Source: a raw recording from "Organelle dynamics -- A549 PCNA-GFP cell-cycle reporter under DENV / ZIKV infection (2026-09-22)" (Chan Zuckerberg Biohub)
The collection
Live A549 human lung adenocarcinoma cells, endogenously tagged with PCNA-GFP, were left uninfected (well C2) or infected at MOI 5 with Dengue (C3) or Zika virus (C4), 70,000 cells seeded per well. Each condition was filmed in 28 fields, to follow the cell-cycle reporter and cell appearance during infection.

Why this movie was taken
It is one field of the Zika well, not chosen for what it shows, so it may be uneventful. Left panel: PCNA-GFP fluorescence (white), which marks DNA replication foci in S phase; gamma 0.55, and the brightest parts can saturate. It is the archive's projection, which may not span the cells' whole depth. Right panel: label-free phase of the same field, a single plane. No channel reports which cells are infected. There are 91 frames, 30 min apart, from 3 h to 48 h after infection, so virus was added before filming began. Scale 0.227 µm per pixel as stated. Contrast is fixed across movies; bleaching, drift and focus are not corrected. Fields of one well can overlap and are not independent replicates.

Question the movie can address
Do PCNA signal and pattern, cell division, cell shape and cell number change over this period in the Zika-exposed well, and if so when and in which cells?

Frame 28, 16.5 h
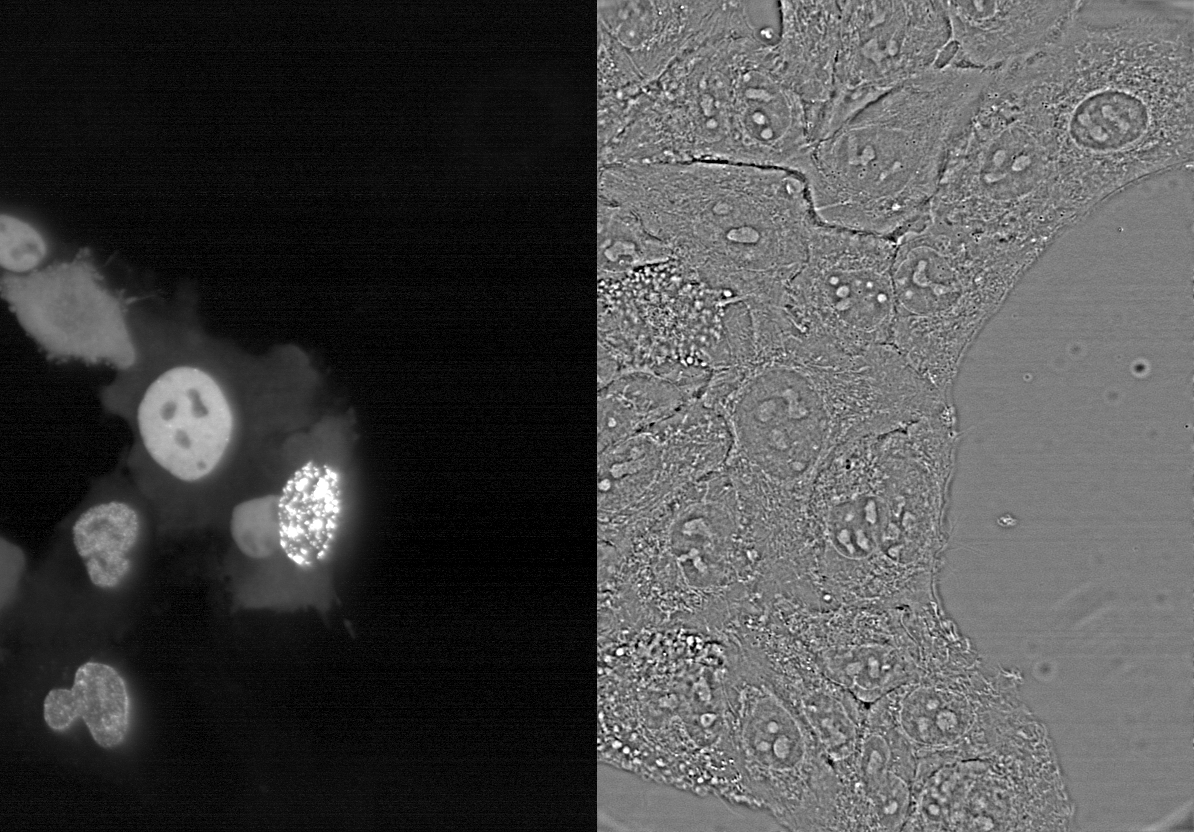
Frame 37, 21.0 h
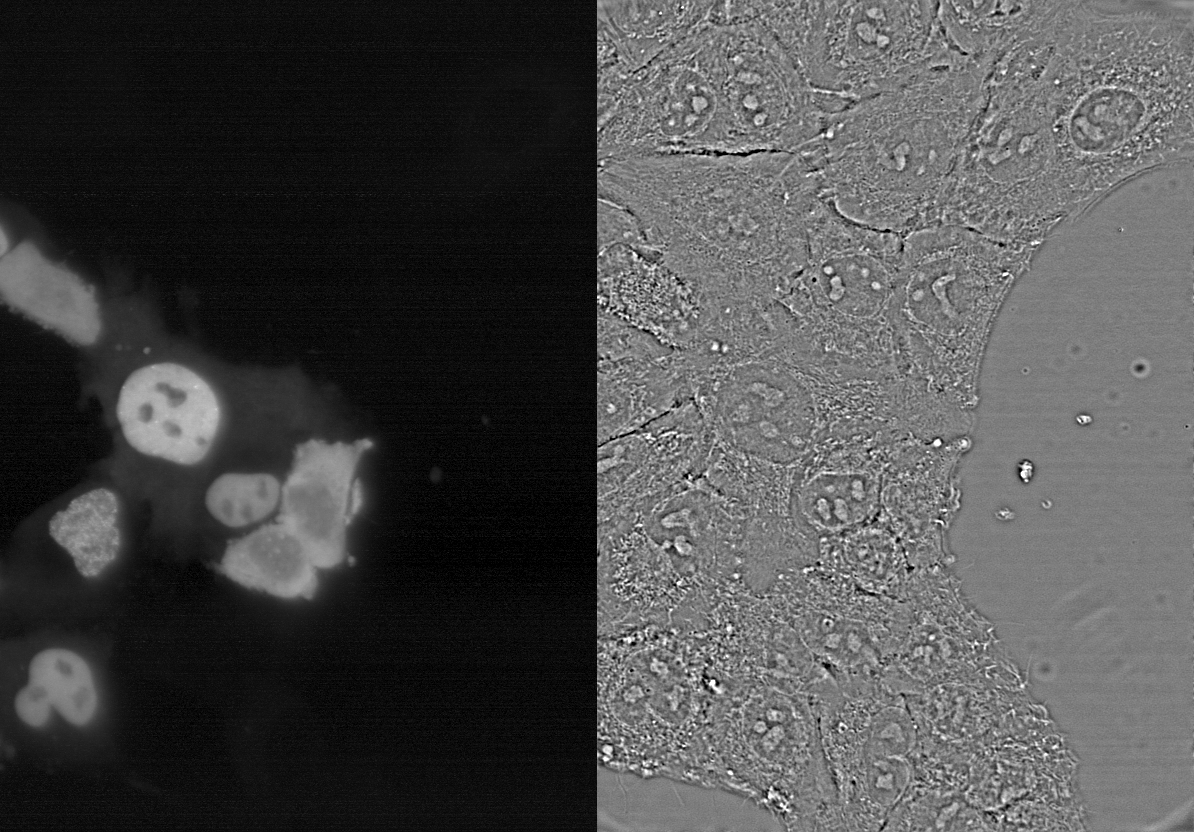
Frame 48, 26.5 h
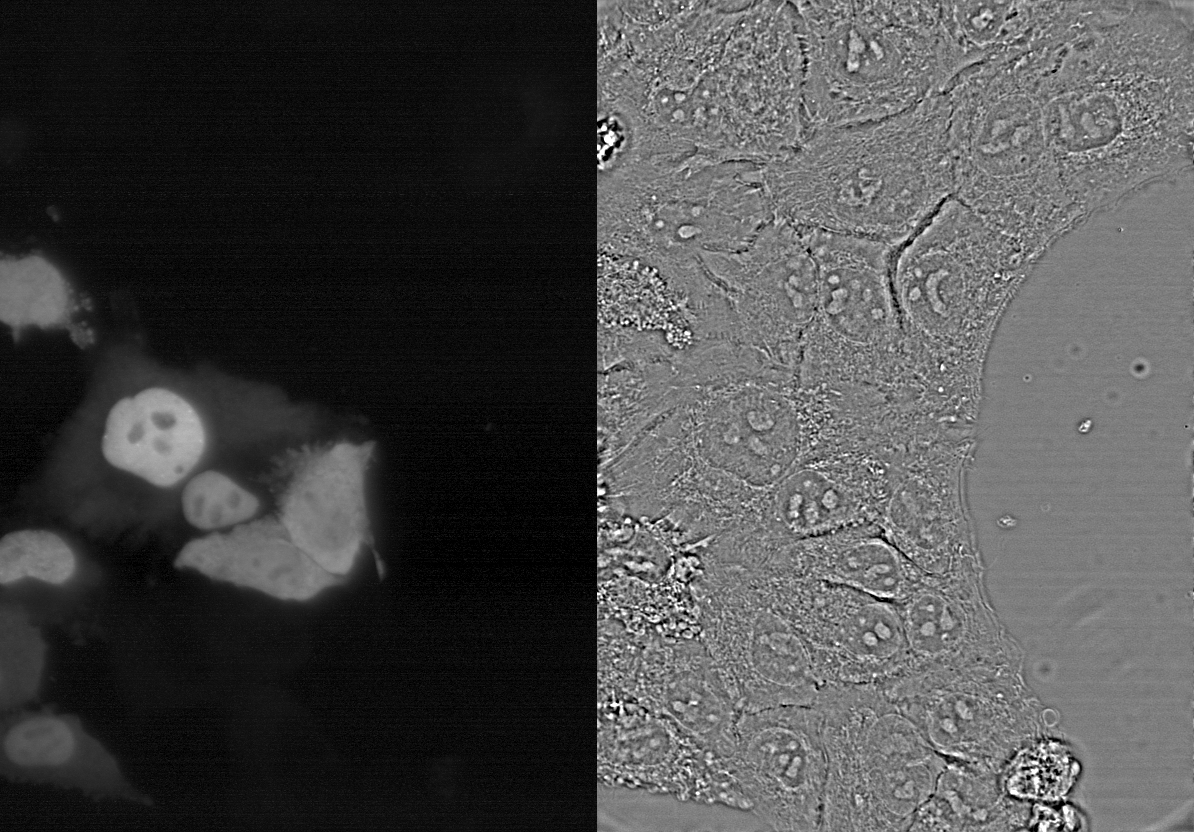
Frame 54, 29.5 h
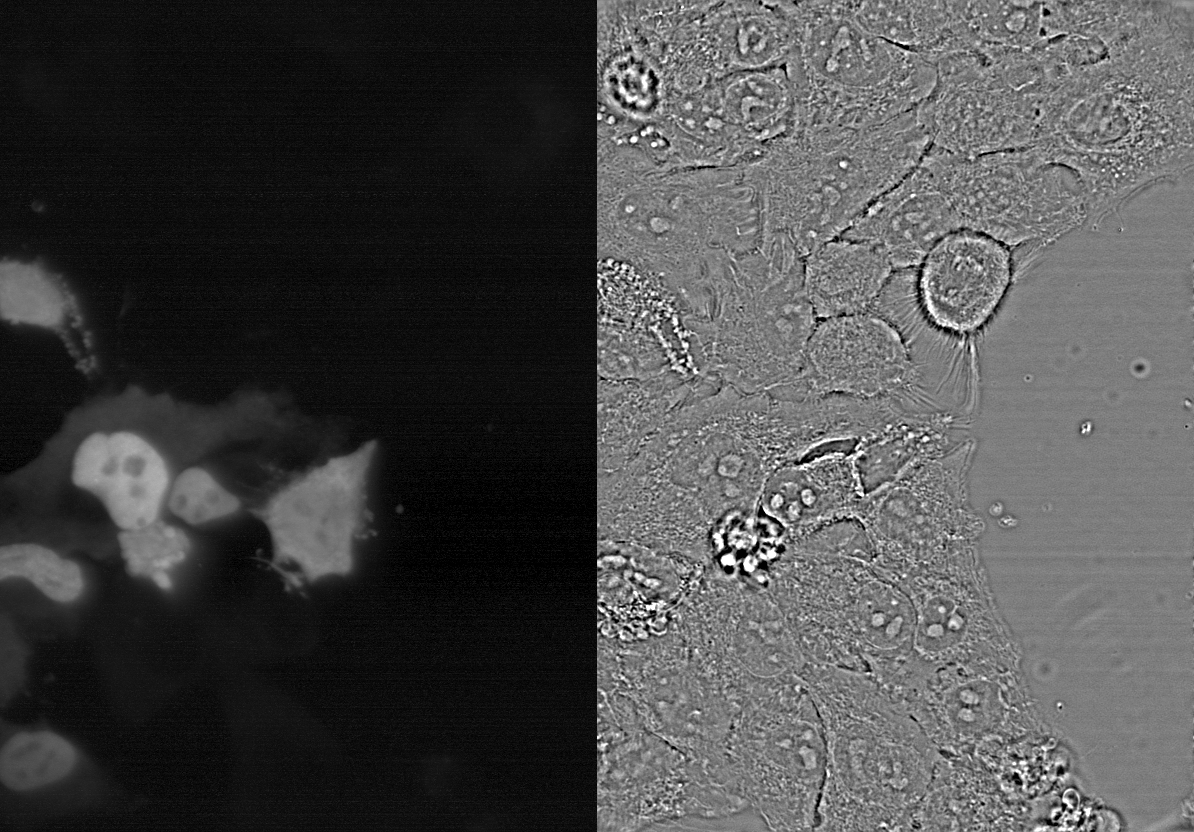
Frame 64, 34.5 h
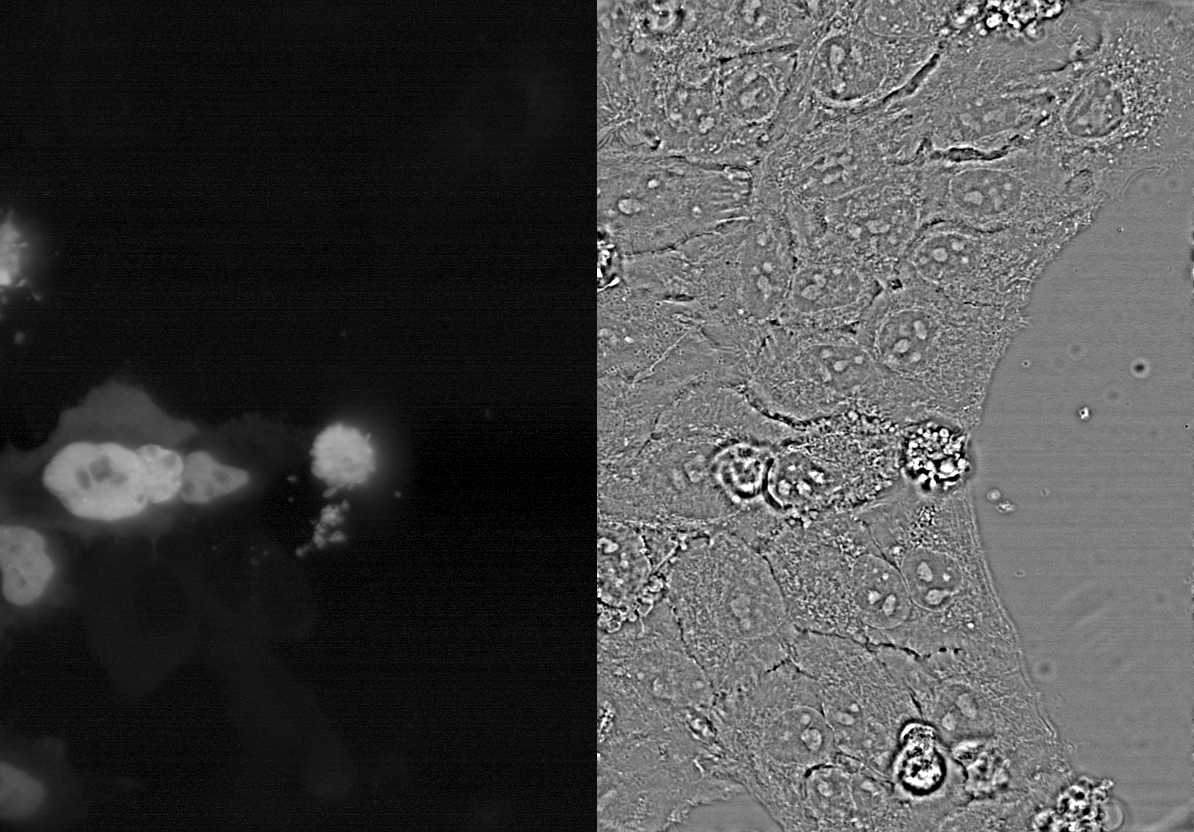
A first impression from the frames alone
Sister cells keep PCNA in the cytoplasm for hours after division, then both die. Seen: PCNA floods the cell at mitosis. In both daughters the nuclear area is dimmer than the cytoplasm at 21.0 h and only about level with it by 26-28 h, although nucleoli are visible. One collapses at 29.0 h and the other by 34.0 h. The earlier 6.5 h division refilled its nuclei within about half an hour. Known: PCNA normally returns by import once the envelope reseals, and nucleoporin cleavage by Zika protease has been reported elsewhere. Inference: import, envelope resealing or PCNA retention failed in a heritable way, perhaps set up in the mother. A similar delay in an uninfected pair argues against a purely viral cause.

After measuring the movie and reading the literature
Newborn sister cells kept PCNA outside nuclei
In one of three divisions measured or followed in this Zika-well field, both daughters left the replication protein PCNA out of their nuclei for over six hours and later died; a milder version in one pair of an uninfected well suggests the virus is not required, but the cause was not tested.

First, what could not be tested: infection status, envelope, pores and independent import are not imaged, and no z-stack is available. Cause and mechanism are therefore untested.

PCNA spreads through the cell when the envelope breaks down in mitosis and returns as daughters rebuild their nuclei. In this field one mother divides between 19.5 and 20.0 h, and 2 of 2 daughters do not refill. Their nucleus/cytoplasm ratios stay near 0.6-0.7 for about 2.5-3.5 h and reach 0.9-1.0 at 6.5 h; later values are unreliable as the cells flatten. None of 11 other daughters measured fell below 1. Nuclear outlines and nucleoli are visible, so these are nucleated cells. One collapses at 29.0 h, the other at 33.5-34.0 h.

A nucleus darker than its cytoplasm is best read as closed but poorly importing (inference). Complete import failure is unlikely, because import-blocked nuclei lack nucleoli (PMC11429855). A shared onset suggests a fault in the mother or the mitosis (inference from one pair). Projection could dilute a true ratio and shapes the late rise; it is less likely to make nuclei darker than cytoplasm, but is not excluded.

Zika is probably not required. In uninfected field C_2_0134 one pair stays evenly filled for about 3.5-4.5 h before irregular nuclei appear, and both cells later collapse. This match is imperfect: it was judged by eye, its nuclei were never clearly dark, and it recovered sooner. It shows that long delays occur without virus, not that the fault is identical.

Several results cut against simple stories. Both daughters in another Zika field died within about 4 h despite filled nuclei, so delayed filling is not a specific herald of death. The two failing mothers were bright, but an equally bright mother refilled its nuclei, and the slower Zika-field mothers were dim, so reporter load does not predict the delay. Four of four daughters in two other Zika fields refilled less strongly (1.2-1.7 at half an hour) than four of four measured controls (2.1-3.0). That favours a viral contribution, but it is post hoc, from few cells of single wells, is open to background bias, and omits the failing control pair. Reported Zika loss of nucleoporins (PMC7354628) makes it plausible, no more.

No paper accompanies the data. Failed nuclear rebuilding followed by apoptosis is known (PMC11379398), so what remains new is one striking, spontaneous sister pair. The deciding test is refilling time for every tracked division in all three wells against brightness, death, an import reporter and viral stain.

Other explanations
1) Zika-driven failure (NS2B3 cleavage of nucleoporins, or NS4A-ANKLE2): about 15%. For: 20 h after infection; 4 of 4 daughters in two other Zika fields were slow (1.2-1.7 at +0.5 h) against 4 of 4 controls at 2.1-3.0. Against: the control pair and its neighbour; 3 of 3 measured daughters/nuclei of the two earlier divisions in this field refilled; infection status unknown; few, non-independent cells. The slow Zika-field mothers were also dimmer, so residual background could pull their ratios towards 1.
2) Reporter load, light damage or local stress: about 15%. For: the two failing mothers are bright (medians 0.63 and 0.89; the latter 26% saturated). Against: the equally bright 10.5 h mother (0.63) refilled both nuclei; the slower Zika-field mothers were among the dimmest (0.19-0.34).
3) Projection geometry alone (cytoplasm above and below normally filled nuclei): about 10%. It would dilute an N/C above 1 but does not readily make the nucleus darker than surrounding cytoplasm unless the cytoplasm is much thicker there; equally compact new daughters elsewhere read above 1. Not testable without the z-stack.
4) Cleaved or altered GFP: about 5%; free GFP should even out rather than read 0.6.

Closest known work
Nearest opened: PMC11429855 (passages). Degrading RanGAP1 or Nup93 before mitotic exit in DLD-1 cells keeps an NLS cargo out of daughter nuclei. Same: cargo left in the cytoplasm of daughters. Differs: engineered, complete block, no nucleoli; here spontaneous, partial, nucleoli visible. Left as new: one unengineered A549 sister pair with PCNA and later deaths.
PMC11379398 (passages): failed nuclear reassembly (Ankle2, BAF, Lamin depletion) in Drosophila triggers apoptosis. Same: bad nuclear rebuilding then death. Differs: fly tissue, genetic depletion, no PCNA timing.
PMC7354628 (passages): Zika reduces TPR, Nup153 and Nup98 by 24 h, with evidence for NS2B3. Differs: in the passages read, no mitotic exit or PCNA.
Not opened, abstracts only: PMC11796389, PMC11103583 (NS4A-ANKLE2; ANKLE2 in envelope reassembly); PMC5180086 (Zika, mitosis abnormalities and death in neural progenitors).

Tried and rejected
- No-nucleus (cytoplast) explanation: rejected, since outlines and nucleoli are visible in both daughters. The 10.5 h division does appear to give a binucleate cell plus a piece with no visible nucleus; that piece is not counted as an import failure.
- Saturation and repeated frames: excluded for the frames checked. Uniform bleaching cannot put a within-frame ratio below 1.
- Percentile contrast index: rejected, because cell edges dominate it (the failing control pair scored 1.8-3.6, overlapping the normal pair's 2.9-3.7). The control pair was timed by eye.
- Two mother-brightness masks (C2_134 f46, C4_205 f14) were too large to be single nuclei and were not relied on.
- First script failed on image shape and was rerun.
- Giant binucleate division in C4_0205: slow refilling by eye, partly off-crop, not measured.

